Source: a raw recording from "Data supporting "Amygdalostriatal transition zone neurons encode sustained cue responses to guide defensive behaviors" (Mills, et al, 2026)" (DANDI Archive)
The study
The authors record neurons of the amygdalostriatal transition zone (ASt), between the amygdala and the tail of the striatum, in freely moving mice during reward- and shock-tone tasks or contextual fear conditioning. They ask how these neurons represent threat and reward cues and how this relates to defensive behaviour.

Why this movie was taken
It is one of many sessions, collected to compare activity across animals and contexts. Male Drd1a-Cre mouse K054 is in the unconditioned (control) context on day 4 of contextual fear conditioning. A head-mounted one-photon Miniscope images a calcium indicator (not named) in Drd1a-expressing neurons; it brightens when a neuron is active. Left: fluorescence, mostly out-of-focus glow. Right: local change from each pixel's baseline (30th percentile in this clip), smoothed in space and over 3 frames, diffuse background subtracted; active cells are bright spots, and paired light and dark edges are residual motion. The excerpt lasts 59.57 s (178 frames, about 0.34 s apart, each averaging 5 raw frames), starting 507 s into the recording. No stimuli are logged, and the mouse's behaviour is not shown. The movie is motion-corrected by the authors and cropped; no bleaching correction was added. Scale not recorded; the picture may be rotated or mirrored.

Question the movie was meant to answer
Which Drd1a-expressing ASt neurons, if any, change their calcium signal in the control context, when, and for how long?

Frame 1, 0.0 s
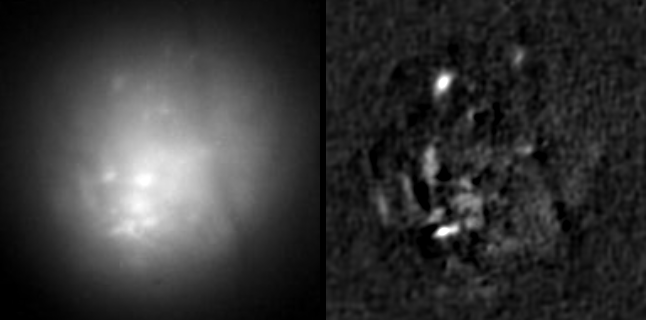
The Drd1a-expressing neurons here, probably mostly D1-type spiny projection neurons as elsewhere in striatum, sit between the amygdala and the tail of the striatum. In other striatal regions, such cells rest hyperpolarised and fire sparsely, needing convergent cortical, thalamic or amygdalar glutamate input to reach threshold. D1 receptors, through Gs and PKA, then make strong inputs more effective. Spikes and dendritic depolarisation admit calcium, which the indicator reports more slowly than the spikes themselves. With no logged stimulus in this control context, the movie probes ongoing activity: which cells turn on, and for how long.

At the start, the population is mostly quiet, with a few cells apparently active. The clearest is an isolated, compact neuron far from the dense cluster; its calcium is well above baseline, with a faint matching spot in the raw fluorescence and no strong dark partner. A second strong signal lies at the edge of the brightly fluorescent cluster, but its dark flank means tissue displacement could contribute. Weaker patches within the cluster, several beside dark edges, cannot yet be assigned to firing cells. Cells that stay bright in the raw image may simply hold more indicator. One frame cannot show whether these signals are rising or decaying.

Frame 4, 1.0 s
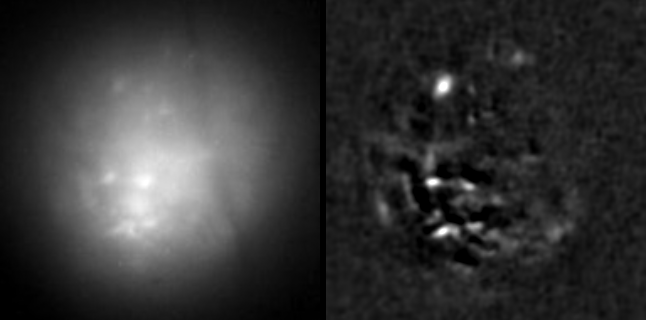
The isolated neuron keeps its calcium high for the whole second, staying compact and nearly as bright with no strong dark partner. That points to a sustained elevation, from continued firing or slow clearance of calcium by pumps and exchangers together with slow indicator unbinding; these frames cannot separate the two. A fainter neuron farther out looks slightly dimmer, perhaps a small transient decaying, but the change is close to the noise.

In the dense cluster, the new signals are probably not new firing. Two cells that were already bright in the raw fluorescence gain bright lower edges and dark upper edges together, growing over about 0.7 s, while their raw brightness barely changes. The isolated neuron drifts slightly the same way, so the tissue probably moved a little under the lens, as in a moving mouse. The cell at the cluster edge stays elevated, but its dark flanks leave activity uncertain. No clear new calcium onset occurs.

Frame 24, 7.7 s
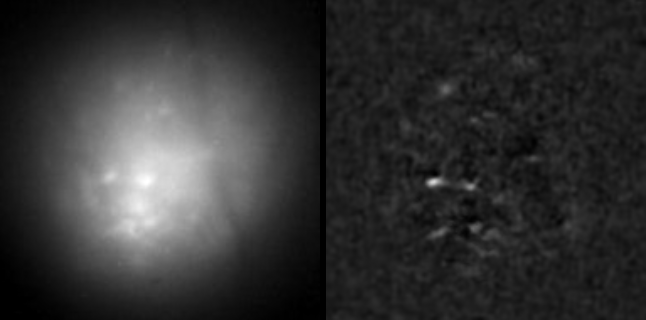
The isolated neuron is now coming off its high calcium. Its signal falls steadily from 1.0 s, is clearly reduced by 3.4 s and is only a faint spot at 7.7 s, with no rebound. Its firing has therefore probably stopped or tapered, letting pumps and exchangers clear the calcium. Such a fall over several seconds is slow for a few spikes with common fast indicators, so dwindling firing or a large calcium load is plausible; the indicator is unnamed, so its own kinetics could contribute.

In the cluster, the paired bright and dark edges fade by 4.4 s, return together at 5.4–6.7 s, then weaken again. That reversible, shared pattern supports tissue movement over synchronous firing. One cell on the side farthest from the isolated neuron also dims, but recovers little when the edges return, so it may include a real calcium decay. The two linked spots stay above baseline with weaker dark flanks, leaving modest activity possible. No clear new onset appears.

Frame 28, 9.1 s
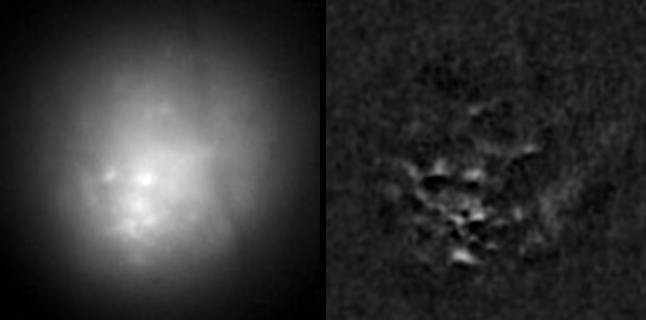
The tissue appears to swing back under the lens, past its usual position, and no neuron clearly starts firing. Across the dense cluster the old bright lower edges fade by 8.4 s. By 9.1 s the two brightest resting cells have the opposite pattern, bright above and dark below, while their raw fluorescence barely changes. Many cells and a broad band beyond the cluster shift together within about 0.7 s, as expected if brain and lens move relative to each other, perhaps as the mouse moves. This reversal weakens my earlier suggestion of modest activity in the two linked spots, whose positions now turn dark.

The isolated neuron fades into background by 8.4 s, consistent with calcium returning to rest, though the displacement could hasten its final loss. One compact patch at the cluster's far margin brightens from 8.4 s with little dark partner; it could be a real transient, but its timing matches the shift, so persistence after the tissue resettles would be the test.

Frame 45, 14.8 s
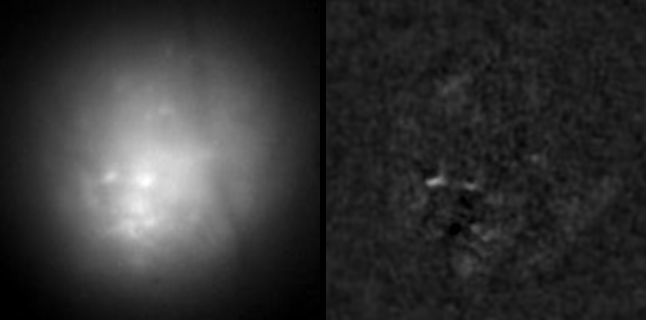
The Drd1a-expressing population gives no clear sign of new firing; its apparent changes mostly follow tissue displacement. Across the cluster, the paired edges strengthen at 10.1 s, weaken by 12.1 s, strengthen again by 13.8 s and largely collapse by 14.8 s. Independent neurons would be unlikely to rise and fall so closely together while their neighbouring edges darken in step. The far-margin patch follows the same cycle and is only faint after resettling, so it largely fails the persistence test; a small calcium signal could remain hidden. At 14.8 s the two brightest resting cells regain narrow bright lower edges, again favouring position over firing.

A long dark band appears beside the cluster at 11.1–12.1 s and is mostly gone by 12.8 s. It is probably a blood vessel's shadow shifting or a brief change in blood volume, since haemoglobin absorbs light, rather than coordinated neuronal silencing. The isolated neuron shows no clear reactivation, consistent with calcium staying near rest.

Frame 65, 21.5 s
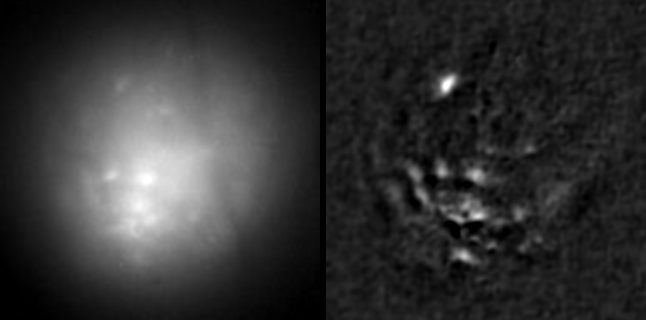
The isolated neuron fires again, giving the clearest new calcium onset so far. Its compact signal emerges at about 19.2 s, is already strong by 19.9 s and peaks near 20.2–20.5 s, with a matching spot in the raw fluorescence. The cluster's paired edges are weakening then, so displacement is a poor explanation. A rise within about 1 s suits a burst of spikes, probably driven by convergent excitatory input, opening voltage-gated calcium channels.

A pair of signals came first. A separate compact neuron, almost two cell-widths from the isolated one, brightens from about 15.1 s and is back down by about 18.5 s. A broad glow centred nearly one cell-width from the isolated neuron, on the opposite side, rises with it and persists until the burst. Edges are strong at the same time, but a similar displacement at 1–3 s produced neither signal, so both are probably calcium, the glow from an out-of-focus cell or dendrites.

By 21.5 s the isolated neuron's signal is smaller and somewhat dimmer, possibly early calcium clearance. The cluster's edges, strong from 15.8 to 19.2 s, now reverse, as at 9.1 s, which again argues against widespread firing there. The isolated neuron's activity is intermittent, recurring after more than 10 s near rest without any logged stimulus.

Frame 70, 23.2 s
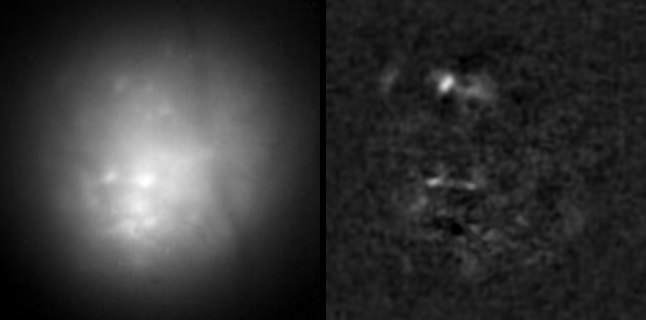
The isolated neuron holds its calcium up for about 4 s after its onset, dimming to about 22.2 s and then levelling off rather than returning to rest. Its compact signal outlasts the cluster's paired edges, which fade together from 22.5 s and nearly vanish by 23.2 s. This strengthens the case for genuine activity, with residual firing or slow calcium clearance sustaining it.

A broader, weaker glow rises beside this neuron from about 21.9 s and persists as the cluster resettles. It lies close to where a separate compact neuron was active at 15–18 s, so it could be that cell again, calcium in the isolated neuron's own dendrites, or out-of-focus neurons sharing the same input; a dark patch along one side leaves local tissue or vessel movement possible. A faint spot on the neuron's other side, clear only at 23.2 s, is too brief to call an onset.

In the cluster, the two brightest resting cells end with only thin bright lower edges, again better explained by position than by firing.

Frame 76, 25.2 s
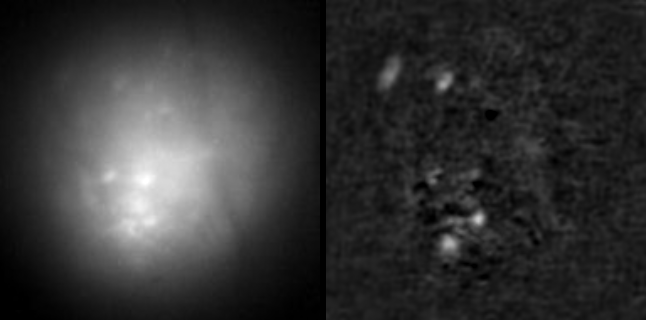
A second Drd1a-expressing neuron, beside the isolated one, now probably becomes active. The faint spot I called too brief at 23.2 s grows into a compact, slightly elongated signal by about 23.9 s. It then holds through 25.2 s while the cluster's paired edges build and collapse, and the raw fluorescence at its site rises faintly in step, so displacement alone explains it poorly. Sustained spiking or slow calcium clearance could maintain the plateau.

The isolated neuron's calcium stays level to about 24.2 s and then falls, and its neighbouring glow weakens. The two neurons therefore overlap in activity but follow different time courses, as expected if each receives its own mix of inputs. Inhibition of one by the other is possible but untested here.

In the cluster, two compact patches appear at 24.9 s and brighten by 25.2 s, one matching a brighter raw spot. They could be calcium onsets, but they arise as the tissue swings back and have dark flanks, so only persistence after resettling would favour firing.

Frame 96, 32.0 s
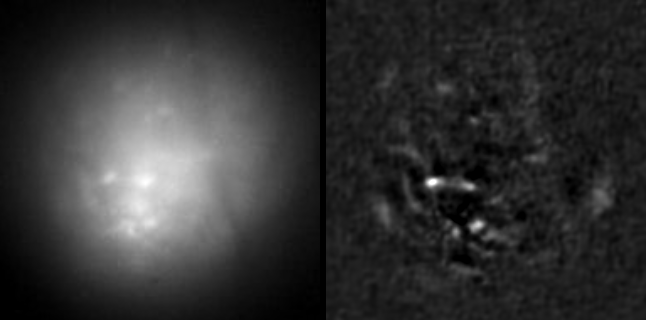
One Drd1a-expressing neuron in the dense cluster now passes the persistence test. The onset I left open at 25.2 s strengthens by 26.3 s, then stays compact through 31.0 s while the surrounding paired edges fade, so it is probably genuine firing. Its slow decline from about 28.6 s suggests spiking tapers as calcium is cleared. A smaller spot beside it, distinct by 27.6 s, also persists but is less secure. The other candidate spreads and fades by 29.6 s; it could be a brief out-of-focus transient or displacement.

The isolated neuron and its elongated neighbour both decline, the isolated one nearer background by 28.6 s and the neighbour lingering to 31.0 s, consistent with separate activity histories.

Broad, faint signals rise on opposite margins from about 29 s. One climbs within about 1 s to a peak at 30.3 s and is already declining at 32.0 s; the other builds more slowly and is still strong then. Their different time courses favour separate deeper neurons over one shared focus change, though vessel changes remain possible. At 32.0 s, strong bright edges return on the two brightest resting cells beside a dark centre, again favouring tissue displacement, which also obscures the active neuron's latest decline.

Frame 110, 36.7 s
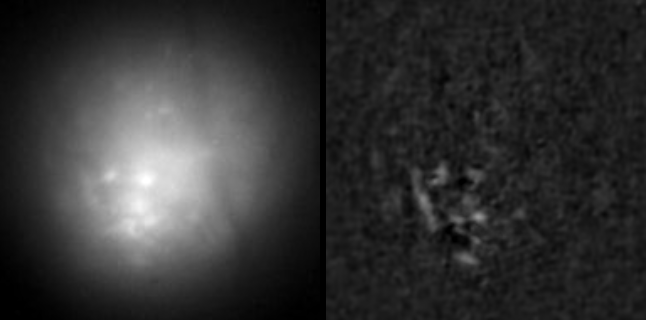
The Drd1a-expressing population mostly quietens outside the dense cluster. The broad signals on the two opposite margins fade gradually from 32.6 s and are nearly gone by 36.7 s. That decline continues while the cluster's paired edges weaken and then reverse, so decaying calcium in out-of-focus neurons is somewhat more plausible, though slow focus or vessel changes could look the same. No clear compact onset appears away from the cluster.

A broad patch at the cluster's margin, near one of the two brightest resting cells, is distinct by 32.6 s and lasts to 35.0 s. It could be a neuron firing, but a thin streak marked the site at 32.0 s and it narrows into a longer one by 36.0–36.7 s as the tissue shifts, so a moving tissue or vessel border seems likelier.

The resting cells' lower edges fade, then give way to upper ones by 36.7 s, again indicating displacement. Across the cluster, a compact spot dims gradually to 35.0 s, perhaps through calcium clearance, but its later shift prevents a firm reading.

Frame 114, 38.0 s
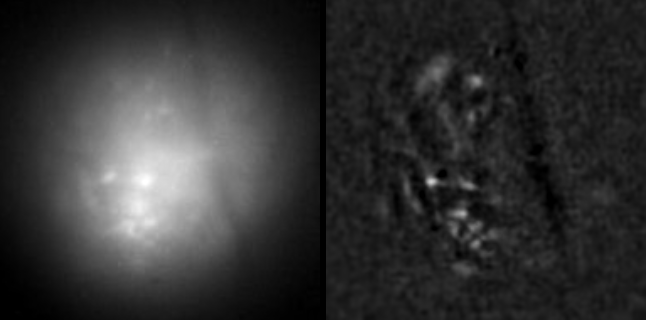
A compact neuron far from the dense cluster shows a likely new calcium onset, and it is not the isolated one. It lies almost two cell-widths away, at the site that was briefly active at 15–18 s, while the isolated neuron shows no compact signal of its own. The new signal is faint at 37.0 s, clear by 37.4 s and still up at 38.0 s, with a faint spot in the raw fluorescence. It begins while the cluster's edges have barely changed, which favours spiking. A broad glow follows within about a second beside the isolated neuron's site, as at 16 s. The same two signals recurring together suggests two cells sharing input, one of them out of focus, though a repeated focus shift could mimic it.

Inside the cluster, a patch also brightens from about 36.5 to 38.0 s. Displacement is small then, so a third active neuron is possible.

A long dark band emerges at 37.0 s, is deepest around 37.4–37.7 s and then weakens. Like the one at 11.1–12.1 s, it is probably a vessel's shadow. Having no obvious bright partner, it may reflect a brief rise in blood volume or a focus change more than a sideways shift. The two brightest resting cells swap upper for lower bright edges by 37.7 s, again indicating tissue movement.

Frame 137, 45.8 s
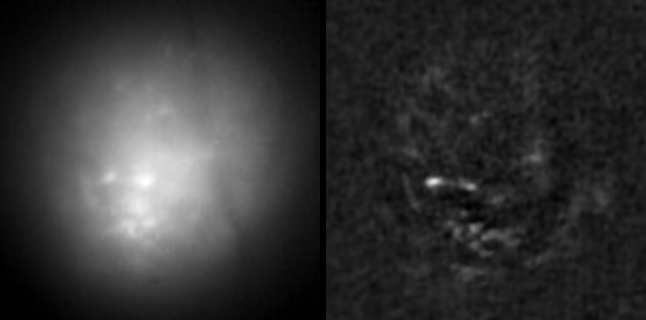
The compact neuron that came on at 37.0 s has a short calcium event: still clear at 39.0 s, it is faint by 40.0 s and gone by about 41 s, consistent with a brief burst followed by calcium clearance. The broad glow near the isolated neuron's site behaves differently, remaining strong through 40.7 s and fading to near background by 45.8 s. That mismatch makes it unlikely to be the compact neuron's dendrites; a separate, out-of-focus neuron with slower or more prolonged activity seems likelier. The isolated neuron itself shows no compact signal.

In the cluster, the patch that began to rise by 37 s peaks at about 40 s and declines over the next 4 s. It outlasts several edge changes, so it is probably a real transient, although its outline is blurred by motion.

On the far margin, the broad patch last bright at 29–36 s returns by 40.7 s, is clearest at 41.7–43.1 s and then dims. With little dark partner and no match to the cluster's edges, it is probably an out-of-focus neuron firing again. A smaller spot nearer the cluster persists from 40.7 s, but it lies near the earlier vessel shadow, so a shifting vessel border remains possible.

The two brightest resting cells' lower edges weaken, return and dip together, again favouring displacement over firing.

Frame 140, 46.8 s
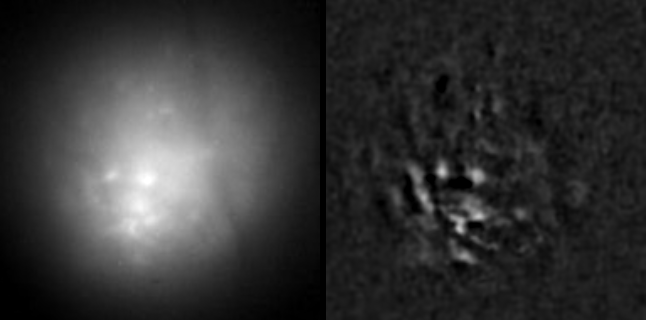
The tissue swings back under the lens, and no Drd1a-expressing neuron clearly begins firing. The two brightest resting cells lose most of their lower bright edges by 46.1 s, then gain upper ones above a deep dark gap by 46.4 s, stronger at 46.8 s, while their raw brightness barely changes. A long streak with a dark flank forms in step at the cluster's margin, probably a vessel or tissue border shifting sideways. This resembles the swing near 25 s, when one neuron proved active afterwards. A broad patch inside the cluster, over a raw spot that now looks more distinct, could likewise hide a calcium onset, so persistence after resettling is again the test.

The smaller spot near the earlier vessel shadow, still present at 46.1 s, largely disappears as the shift grows, leaving calcium decay and displacement inseparable. The isolated neuron's own site turns into a compact dark spot with the same shift. It also dipped at 9–10 s, when the tissue moved the same way, so the dip is probably the cell's resting glow moving or defocusing rather than silencing, though lower resting calcium cannot be excluded.

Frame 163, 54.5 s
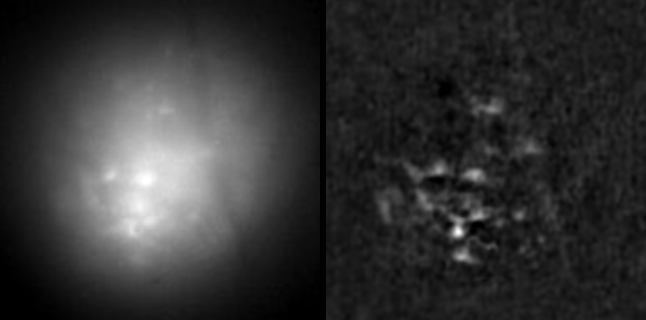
Within the dense cluster, at least one Drd1a-expressing neuron probably remains active. Paired edges dominate through 51.8 s, when they are strong, then weaken greatly by 53.2 s, yet a compact spot over bright raw fluorescence remains. It brightens again by 54.5 s, which suits repeated spiking, although a small residual offset could contribute. A broader patch at the nearby margin also remains but has followed the displacement throughout, so it is not convincing. The broad patch suspected at 46.8 s nearly disappears as the tissue resettles, so it largely fails the persistence test.

Two onsets appear as the edges fade. A neuron lying between the cluster and the isolated neuron, about three cell-widths from the latter, brightens from about 52.5 s and is clear at 54.5 s over a faint raw spot. It is not the isolated neuron, whose site stays dark. The broad signal on the cluster-side margin, seen at 0 and 30 s, also rises again between 52.5 and 54.2 s and is already fading. Neither follows the remaining displacement closely, so both are probably calcium.

A long dark band, deepest at 49.5–50.5 s and gone by 51.8 s, again suggests a vessel's shadow or blood-volume change rather than neuronal silencing.

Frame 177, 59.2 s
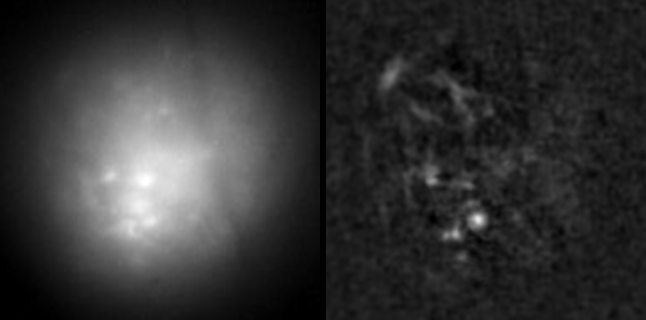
One Drd1a-expressing neuron inside the dense cluster fires, giving one of the clearest events of the clip. Its calcium climbs between 55.2 and 56.2 s, over a raw spot that also brightens, and stays high through 58.6 s. The tissue swings strongly during the rise, so displacement may exaggerate its steepness. It cannot readily explain the persistence: at 59.2 s the signal is dimmer but still compact and round, although the cluster's paired edges and its own dark flank have almost gone. A spike burst followed by tapering firing and calcium clearance fits better. A weaker patch beside it rises and fades with it, perhaps a dendrite, a neighbour or residual motion.

The compact spot active at 54.5 s stays up until about 58 s and then weakens. The neuron that came on by 54.5 s between the cluster and the isolated neuron declines gradually, to roughly half by 57 s.

The elongated neighbour of the isolated neuron probably fires again. Its site, quiet since about 35 s, brightens from 58.2 s in the same place and with the same slanted shape as at 24 s, and the raw fluorescence rises with it. Thinner streaks nearby appear at the same time as the tissue shifts and are more likely vessel or tissue borders.

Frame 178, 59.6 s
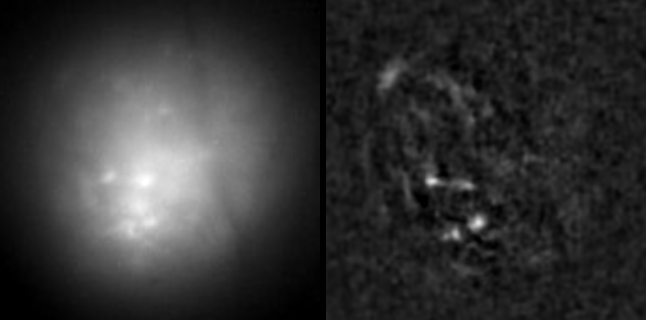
The Drd1a-expressing neuron that fired inside the dense cluster still holds raised calcium as the clip ends, about 4 s after its rise began. Its signal is slightly dimmer and less round than at 59.2 s, consistent with continuing clearance. The tissue shifts again, however: the two brightest resting cells regain sharp lower edges, and dark flanks and wavy streaks reappear around the active neuron. Its change of shape is therefore probably displacement, and 0.3 s is too short to measure decay. The compact spot beside it persists at similar strength, leaving modest ongoing activity possible. Far from the cluster, the elongated neighbour's signal is still rising and now matches its earlier peak, so its second bout is cut off by the end of the clip.

Over the minute, convincing activity is confined to a few neurons, firing at different times and staying elevated for roughly 2 to 8 s, and several sites came on more than once. That fits sparse, largely independent firing without a logged stimulus, although motion may hide weaker events, and behaviour cannot be linked here.

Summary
Drd1a-expressing ASt neurons, like D1 neurons elsewhere in striatum, probably rest hyperpolarised until convergent glutamate input makes them spike. Calcium then enters and is cleared over seconds. Here most cells stayed near baseline while a few fired, without any logged stimulus. The isolated neuron began with high calcium, declined from 1.0 s and reached background by 8.4 s; it fired again from about 19.2 s, peaking by 20.5 s and fading by about 28 s. A different compact neuron nearby was briefly active at 15–18.5 s and 37–41 s, each time with a longer-lasting broad glow close to the isolated neuron. An elongated neighbour was active from about 23 to 31 s and came on again from 58.2 s. In the dense cluster, a neuron rose at 24.9–26.3 s and declined from 28.6 s; essentially the same site rose again at 55.2–56.2 s and stayed elevated to the end. The two brightest resting cells changed mainly as paired edges that repeatedly reversed, indicating tissue movement rather than firing.

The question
Partly answered. Two neurons change convincingly: the isolated one (0–8 s and 19.2–28 s) and one in the cluster (about 25–31 s and 55.2–59.6 s). Probable are the elongated neighbour (23–31 s and from 58.2 s), the nearby compact neuron (15–18.5 s and 37–41 s), a cluster patch (37–44 s), a neuron between cluster and isolated cell (from 52.5 s), and broad signals on two margins (about 29–36 s, then one at 40–46 s and the other at 52.5–56 s). A smaller spot beside the cluster neuron is less secure. Elevations last roughly 2–8 s, including slow clearance, and the first and last are cut off by the clip. The frames at 0.0, 32.0 and 59.6 s show active sites; 14.8 and 45.8 s show mainly residual edges. Motion hides weak events, the percentile baseline can hide steady firing, and one clip without behaviour or comparison cannot show a context effect.

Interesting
1. A compact neuron and a broad glow about three cell-widths away came on together twice, near 16 s and 37.5 s, and each time the compact signal ended first. They could be two neurons sharing input, one out of focus, or a recurring focus shift; confidence is moderate that the pairing is real and low on its cause. Correlating the two sites over the full session against shuffled and motion-matched periods, and two-photon imaging across depths, would test this.

2. Long dark bands appear near 11–12, 37–38 and 49.5–50.5 s, along the same line. They could reflect changes in vessel diameter or blood volume, or focus shifts; confidence is low to moderate. Calcium-independent excitation or haemoglobin-absorption imaging with head-motion recording could separate these.

3. The same cluster site and a smaller spot beside it are bright at both 32.0 and 59.6 s. In the second bout the smaller spot was raised several seconds before the neuron rose, which argues against scattered light alone; neighbouring neurons or motion remain possible. The neuron's recurrence is fairly secure, the pairing is not. Source extraction with motion-matched controls would test this.

